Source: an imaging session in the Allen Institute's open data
# A motor cortex neuron returns to its old bursts as water gets harder to earn

Before the task began, one neuron in the motor cortex of this mouse was already bursting in bouts. Its brightness was then made to drive a water spout toward the mouth. After a half-minute flurry it nearly stopped bursting, and the mouse was rewarded on every trial anyway. The experimenter made the task harder, the mouse began to fail, and over the next few minutes the bursts came back.

From the first minutes to the last, this looks like a neuron learning a new skill. But the late bursts were roughly as common as those at rest, involved the same neighbouring cells, and often came when they could not move the spout. As the task got harder, the circuit seems to have returned to a state it already had. Whether reward caused that return is something one session in one mouse cannot settle.

## The circuit and the task

Layer 2/3 of motor cortex is a recurrent network that receives sensory and thalamic input and excites the deeper cells that send commands out of the cortex. A brain-computer interface gives one of its neurons a direct effect on the world. The animal is not told which neuron it is, and must find some action or internal state that drives it.

Here 32 hand-picked cells were imaged 58 times a second, 150 micrometres deep in the primary motor cortex of a five-month-old, water-restricted female. They are presumably excitatory neurons, although the records do not name the calcium indicator or say how much training she had had. Their fluorescence is an indirect measure of firing and includes some light from surrounding fibres.

After 104 seconds of rest came 25 minutes of task. A tone opened each trial, and the spout advanced at a speed set by how far one cell, the conditioned neuron, exceeded a brightness threshold. If the spout covered 7 millimetres within 10 seconds, a lick released water. Three seconds later the spout withdrew, but after a success it first waited for the neuron to be briefly quiet. The spout arrived on 127 of 143 trials. The neuron's brightness predicted the travel times almost exactly (correlation 0.98), confirming that this cell was in control.

Below, baseline is the low level a cell holds during trials, followed as it slowly drifts, and a burst is any time spent more than 50% above it. "Early" means 39 trials from half a minute to six minutes into the task. "Late" means 63 trials from minutes 11 to 23.

## The neuron stayed quiet while water was easy

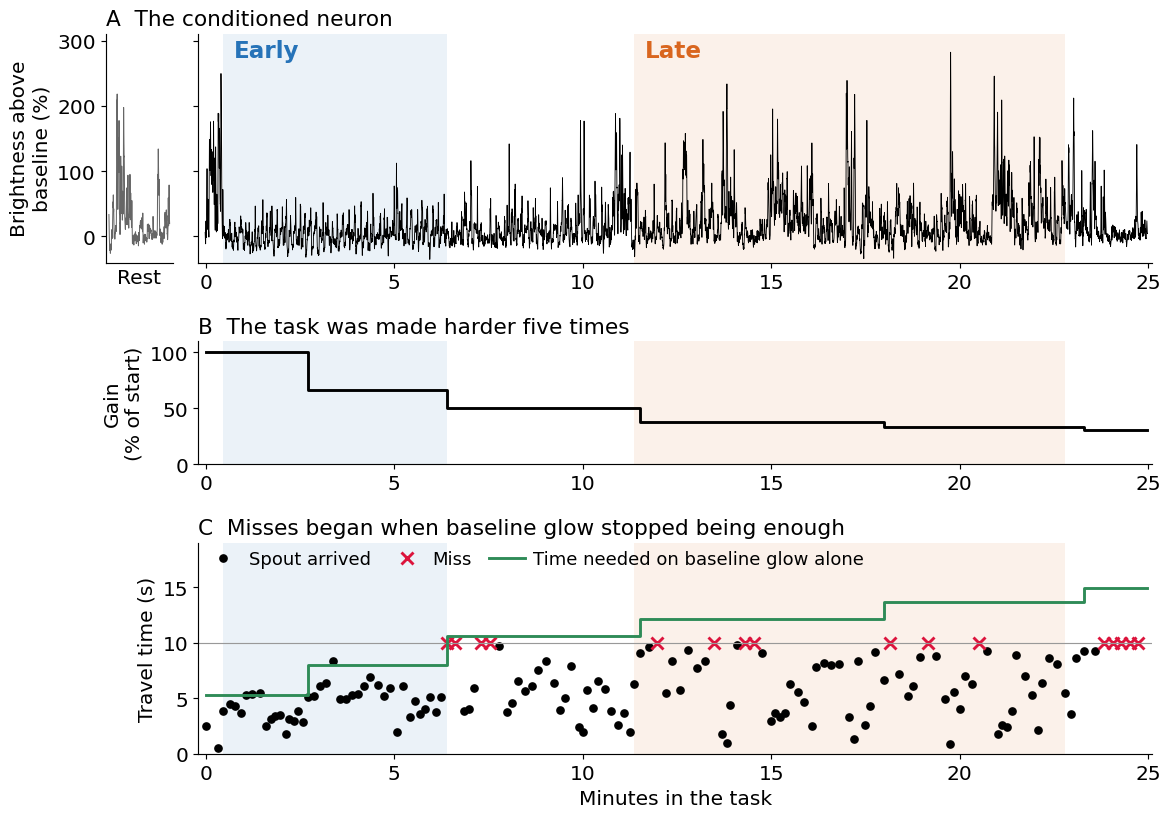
The threshold lay about 14% below the conditioned neuron's baseline, so the spout crept forward even when the cell did nothing special. This baseline glow supplied about two thirds of the early drive. Alone, it would have delivered the spout in 5.3 seconds at the starting gain, meaning the spout speed per unit of brightness.

The experimenter cut the gain five times, ending at 31% of its first value. After the first cut, glow alone needed 8.0 seconds and the mouse still never failed. After the second it needed 10.6 seconds, just over the limit. The first miss came on that very trial, the 42nd, and three more followed within the next six. On those four the neuron had sagged to about baseline; its usual early activity would still have succeeded nine times in ten.

The cuts also loosened the demand for quiet between trials. At first the neuron had to stay below a level about 10% above baseline, and by the end about 50% above.

At rest the neuron had been bursting 17% of the time against its lower resting baseline, or 12% against the task's, mostly in one half-minute bout. It burst 61% of the time in the opening half minute of the task, but only 2% through the early trials. It had clearly not lost the ability, but success did not require it. One guess is that a thirsty mouse receiving regular water settles into waiting and drinking, a state in which this cell gets little input. The strict early wait may also have discouraged bursts, since the opening flurry held up the second trial for 14 seconds.

## Bursts returned over minutes but added little to success

Bursting crept up from about the fifth minute, rose steeply around the tenth, and filled 19% of the late period. Other reasonable choices of baseline give 16 to 21%. The neuron's drive to the spout on a typical trial grew by half, and the spout arrived on 56 of the 63 late trials.

The change mattered, though less than the ninefold rise in bursting suggests. The neuron's early activity, played against the late gains, would have succeeded about 64% of the time, compared with 84% for its late activity treated the same way. Its baseline also rose by 3 to 4%, which could be steady firing or optical drift. With the threshold so close, that small rise alone would have lifted success to 76%. Taking the bursts out of the late activity cost only 6 to 9 percentage points.

The neuron did not answer each setback with more effort. After four of the five gain cuts, its drive over the next five trials was lower than over the previous five, perhaps because cuts tended to follow good runs. Trials after a miss were not reliably stronger either. Bursting also began to rise slightly before the first miss. This pattern suggests a slow shift in the input the cell receives, more than a correction made trial by trial.

The bursts are unlikely to be an artefact of brain movement. Measured displacement predicted only about a tenth of the neuron's variation, and the brain moved about as much early as late.

## Most of the late bursting fell between trials

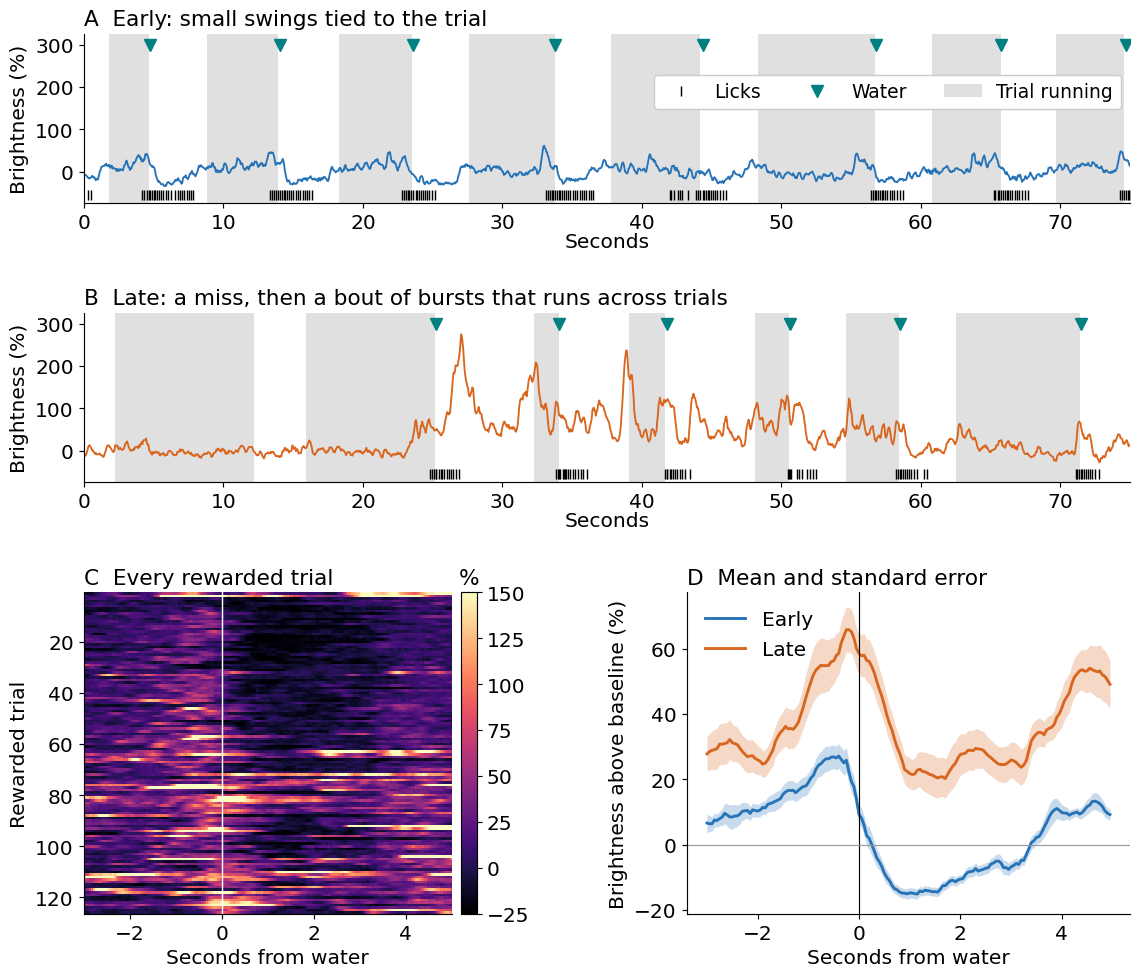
Early on, the neuron's small swings followed the trial closely. It brightened as the spout approached and dimmed while the mouse drank. That rhythm survived late in the session, with large, irregular bursts added on top. Between one and three seconds after water, when activity could earn nothing, the neuron burst on 1 of 39 early rewarded trials and 25 of 55 late ones. The share of its bursting that fell between trials rose from 20% to 60%, although those intervals took up only 42% of the late period.

The task itself is enough to produce this imbalance, because a burst ends a trial quickly and then spills into the pause. A simulated neuron with the same late activity but no knowledge of the trials put 59% of its bursting there, so the real cell did no better than a blind one. Timing bought little speed either. Early activity, dim during drinking and brighter in trials, delivered the spout in 4.6 seconds on average, against 5.9 seconds for trials started at arbitrary moments. Late activity took 6.1 seconds against 6.4.

One change did point toward better timing. The neuron's brief response to the tone grew from 1% to 11% of baseline (p = 0.008). The typical neighbour's did not change, although two neighbours gained about as much.

Published work on this task found something tidier. Across ten mice, conditioned neurons increased their activity mainly just before and after reward, with little change before the tone, and most spout travel came in the final second (Daie and colleagues, bioRxiv, 2026). Here the final second carried only a quarter of the travel on a typical late trial. Activity just before the tone rose from 11% to 45% above baseline, though the looser demand for quiet may have contributed. A guess is that the creeping spout weakened the lesson. When the spout moves regardless, feedback says little about which moment of activity deserved the reward.

## The active state outlasted single trials

Late bursts came in bouts that could run through drinking, the pause and the next tone. Strong trials tended to follow strong trials (correlation 0.33, p < 0.01 against shuffled order), but this persistence was gone two trials later.

A burst after water held up the next trial, lengthening the wait for quiet from 0.4 to 1.3 seconds on average. Yet the next trial then took a median of 4.4 seconds, against 8.0 seconds otherwise (p = 0.01). A burst's afterglow cannot easily explain this, since the cell had first dimmed to about 20% above baseline. Whatever drove the neuron was probably still there after the lull.

During the 16 missed trials the neuron averaged just 3% above baseline, while glow carried the spout a median of 5.8 of the 7 millimetres. The session ended with five misses in a row, little bursting and no licks on the spout, even when it once stopped half a millimetre short. Licks per reward had already fallen from 12 to 9, so the mouse was probably losing interest in water.

Mice are known to pass through performance states that track arousal and uninstructed movement (Hulsey and colleagues, Cell Reports, 2024). Bouts of fidgeting or postural effort would fit the persistence seen here. No video or pupil record was available to test that.

## The conditioned neuron peaks as the spout comes within reach

The tongue first touched the spout a median of 0.4 seconds before it finished its travel, with about a millimetre to go. Licks that fell short went unrecorded. The conditioned neuron's average activity peaked within a tenth of a second of that first contact, both early and late. It rose into the contact on 32 of the 39 early trials, then fell as licking continued.

Much of this peak is unavoidable, because high activity is what brings the spout within reach. That selection alone would give a rise on about two thirds of trials. Late in the session it would give 45% above baseline in the final second, close to the 53% the neuron reached. Early, it would give only 12% against an actual 22%. On five missed trials the mouse licked at a spout that never arrived, and each time the neuron brightened, by 16 to 116% of baseline. The peak therefore does not need water, but on four of the five the spout was still moving, so the brightening may itself have allowed the contact.

The early excess hints that the cell receives input tied to starting a lick or to sensing the spout nearby. That would close a helpful loop, in which the approaching spout prompts the mouse to reach and the reach drives the cell that finishes the approach. Licking does not explain the late bursts after water, however. The mouse licked about nine times per reward whether or not they occurred.

## Trial events excite the network and also move the brain

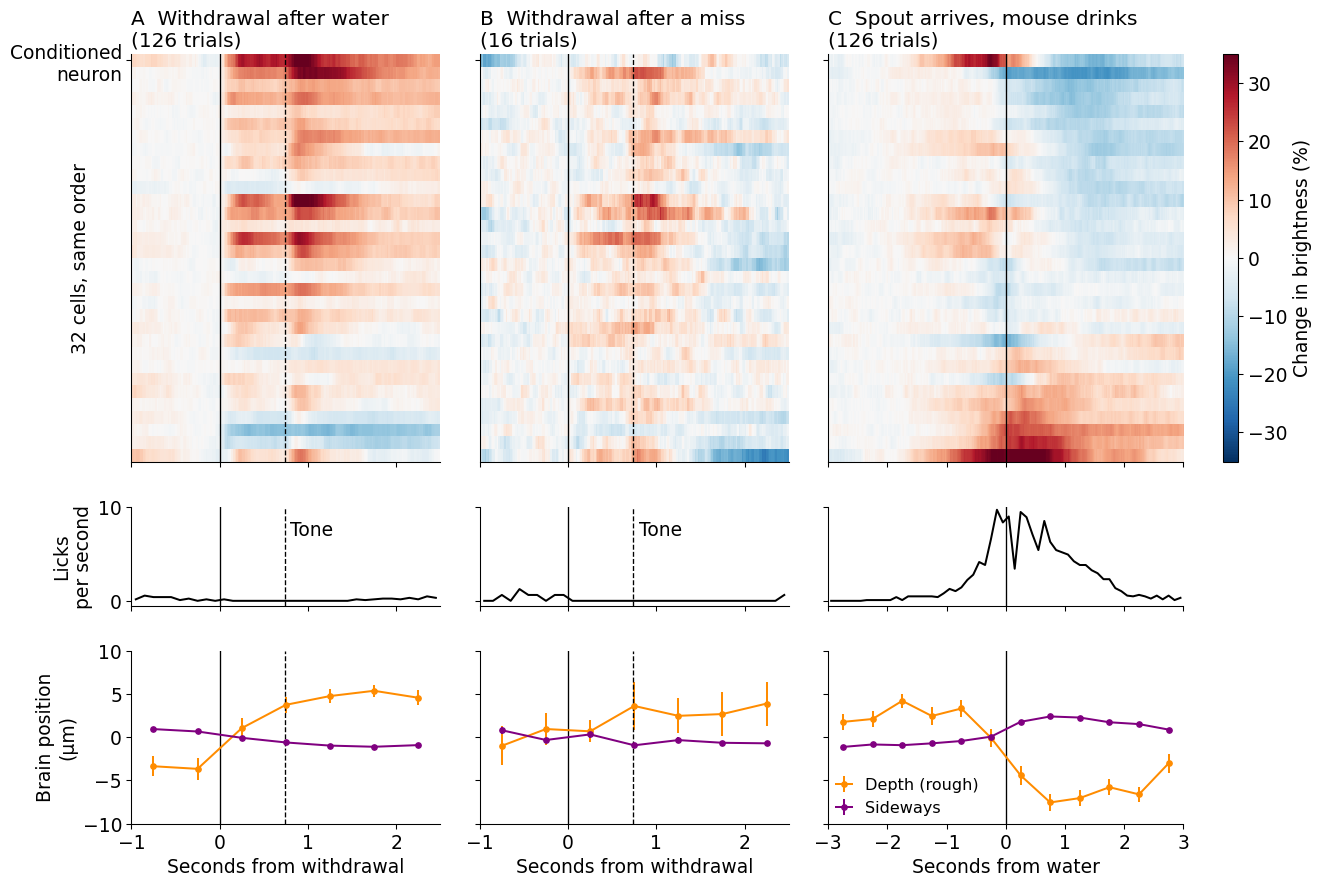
The first event of each trial, for these cells, was the withdrawal of the spout about 0.74 seconds before the tone. Twenty of the 32 brightened, by a median of 9%, and five dimmed (each p < 0.01 against shifted timing). The rise began within a tenth of a second. The tone then evoked a second, equally quick rise in 23 cells, with a median of 7% and a maximum of 21%. The mouse hardly licked at either moment. The tone response came with little brain movement and also appeared after misses, making it the firmer sign of real input.

Drinking divided the cells differently. Eight brightened and 13 dimmed. During drinking the brain shifted about 3 micrometres sideways and, by a rough estimate, 10 in depth. That displacement could account for around 70% of these changes. Real lick-related firing and cells sliding through the focus cannot be separated here, and the same doubt applies to the conditioned neuron's early dimming.

When the spout withdrew after water, the brain moved back about 6 micrometres in depth, and the cells that brightened tended to be those that had dimmed during drinking (correlation −0.58). After misses, with no drinking and little shift, that opposition faded (−0.15). So did most of the dimming at withdrawal, and the conditioned neuron's own rise vanished. Up to half of the group's withdrawal response may therefore be tissue returning to focus as the mouse leaves its drinking posture.

The remainder looks like firing, since the other 19 of the 20 cells still rose after misses, at about half the size. The sound or touch of the moving spout, or a quick orienting movement, probably supplies this input. Either way, brightening before the tone need not reflect preparation.

Most cells kept their place in the trial. A cell's early and late time courses correlated at a median of 0.75, against 0.16 for different cells, and 26 of 32 exceeded 0.5. Repeatable brain movement may contribute to that stability, but the pattern of tone responses across cells also held (0.72).

## The late network resembled the resting one

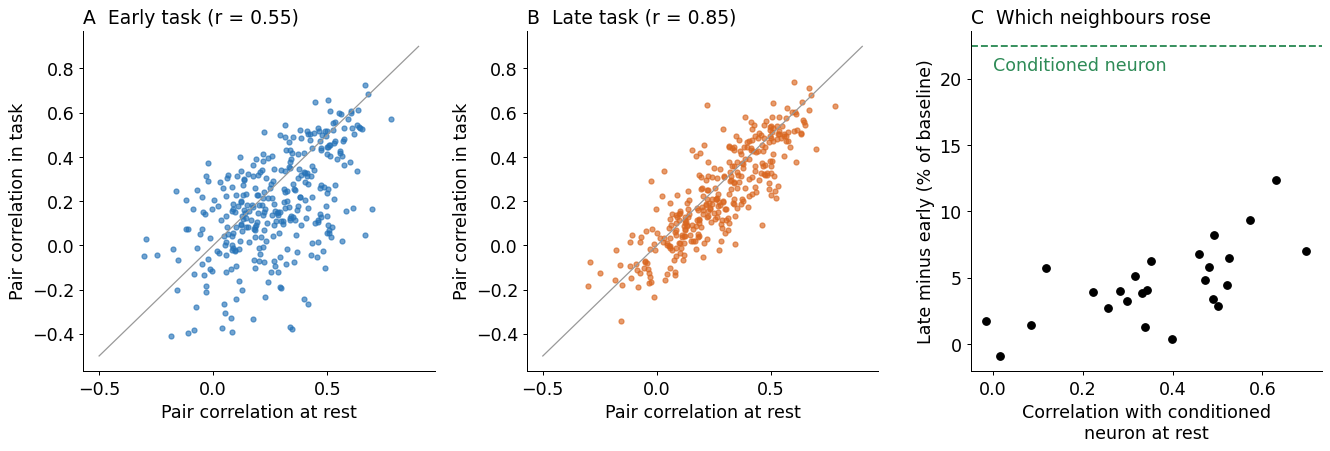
Cells that fluctuated together at rest did so in the task, and increasingly so. Among the 26 cells with a clean resting signal, the pattern of pairwise correlations, slow drifts aside, matched rest at 0.55 early and 0.85 late. Shuffled cell identities never exceeded 0.42. The average pair correlation changed little, being 0.27 at rest, 0.18 early and 0.23 late, so the main change was in which cells went together.

The growing resemblance held without the fluctuation common to all cells (0.52 to 0.72). It also held within trials alone, away from most drinking (0.62 to 0.85). The neighbours that joined the conditioned neuron's largest late bursts were largely those that had joined them at rest (correlation 0.77). Rest need not mean stillness: the brain jolted sideways about three times as often during resting bursts as between them, so the mouse was probably moving then.

Measured above each cell's drifting baseline, the conditioned neuron nonetheless changed most. Its mean rose by 22% from early to late, against 12% for the next cell and 4% for the median neighbour. During its largest bursts it rose by about 130% while the median neighbour rose by 10%, far too uneven for a general glow from surrounding tissue. Still, 30 of its 31 neighbours rose too, and activity shared with them could account for about half of its increase. With the slow and possibly optical drifts left in, 22 neighbours rose and it barely led, by 28% to 27%. It was also chosen by the experimenter and was already a strong burster, so its first place does not prove that reward singled it out.

Neighbours more closely tied to it at rest rose more above their baselines (rank correlation 0.65). Their ties to the population as a whole predicted the rise about equally well (0.63), and the special link to the conditioned neuron was not significant once those were allowed for. The simplest mechanism is a shared input that returned and reached each cell with its existing strength, although light from surrounding fibres could supply part of both the neighbours' ties and their small rise.

## What this adds

Other work, in monkeys, has found that rapid learning of such interfaces largely preserves the correlation structure of motor cortex (Sadtler and colleagues, 2014; Golub and colleagues, 2018). Daie and colleagues showed in mice that local connections can nevertheless change. This session did not measure connections. It shows that the early task, with its easy rewards, was the period least like rest, and that harder conditions coincided with a return to the resting pattern.

My guess is that the mouse drifted into, or rediscovered, an active bodily state that happens to drive this cell, and that reward helped keep it there. The growing tone response may be the start of something more specific. Fading thirst and growing restlessness could produce much the same record, because difficulty, elapsed time and the tolerance for bursts between trials all rose together. Restoring the easy gain late in a session, while keeping the loose demand for quiet, would separate the two accounts: bursts maintained by need should fade again, while bursts caused by restlessness should continue.

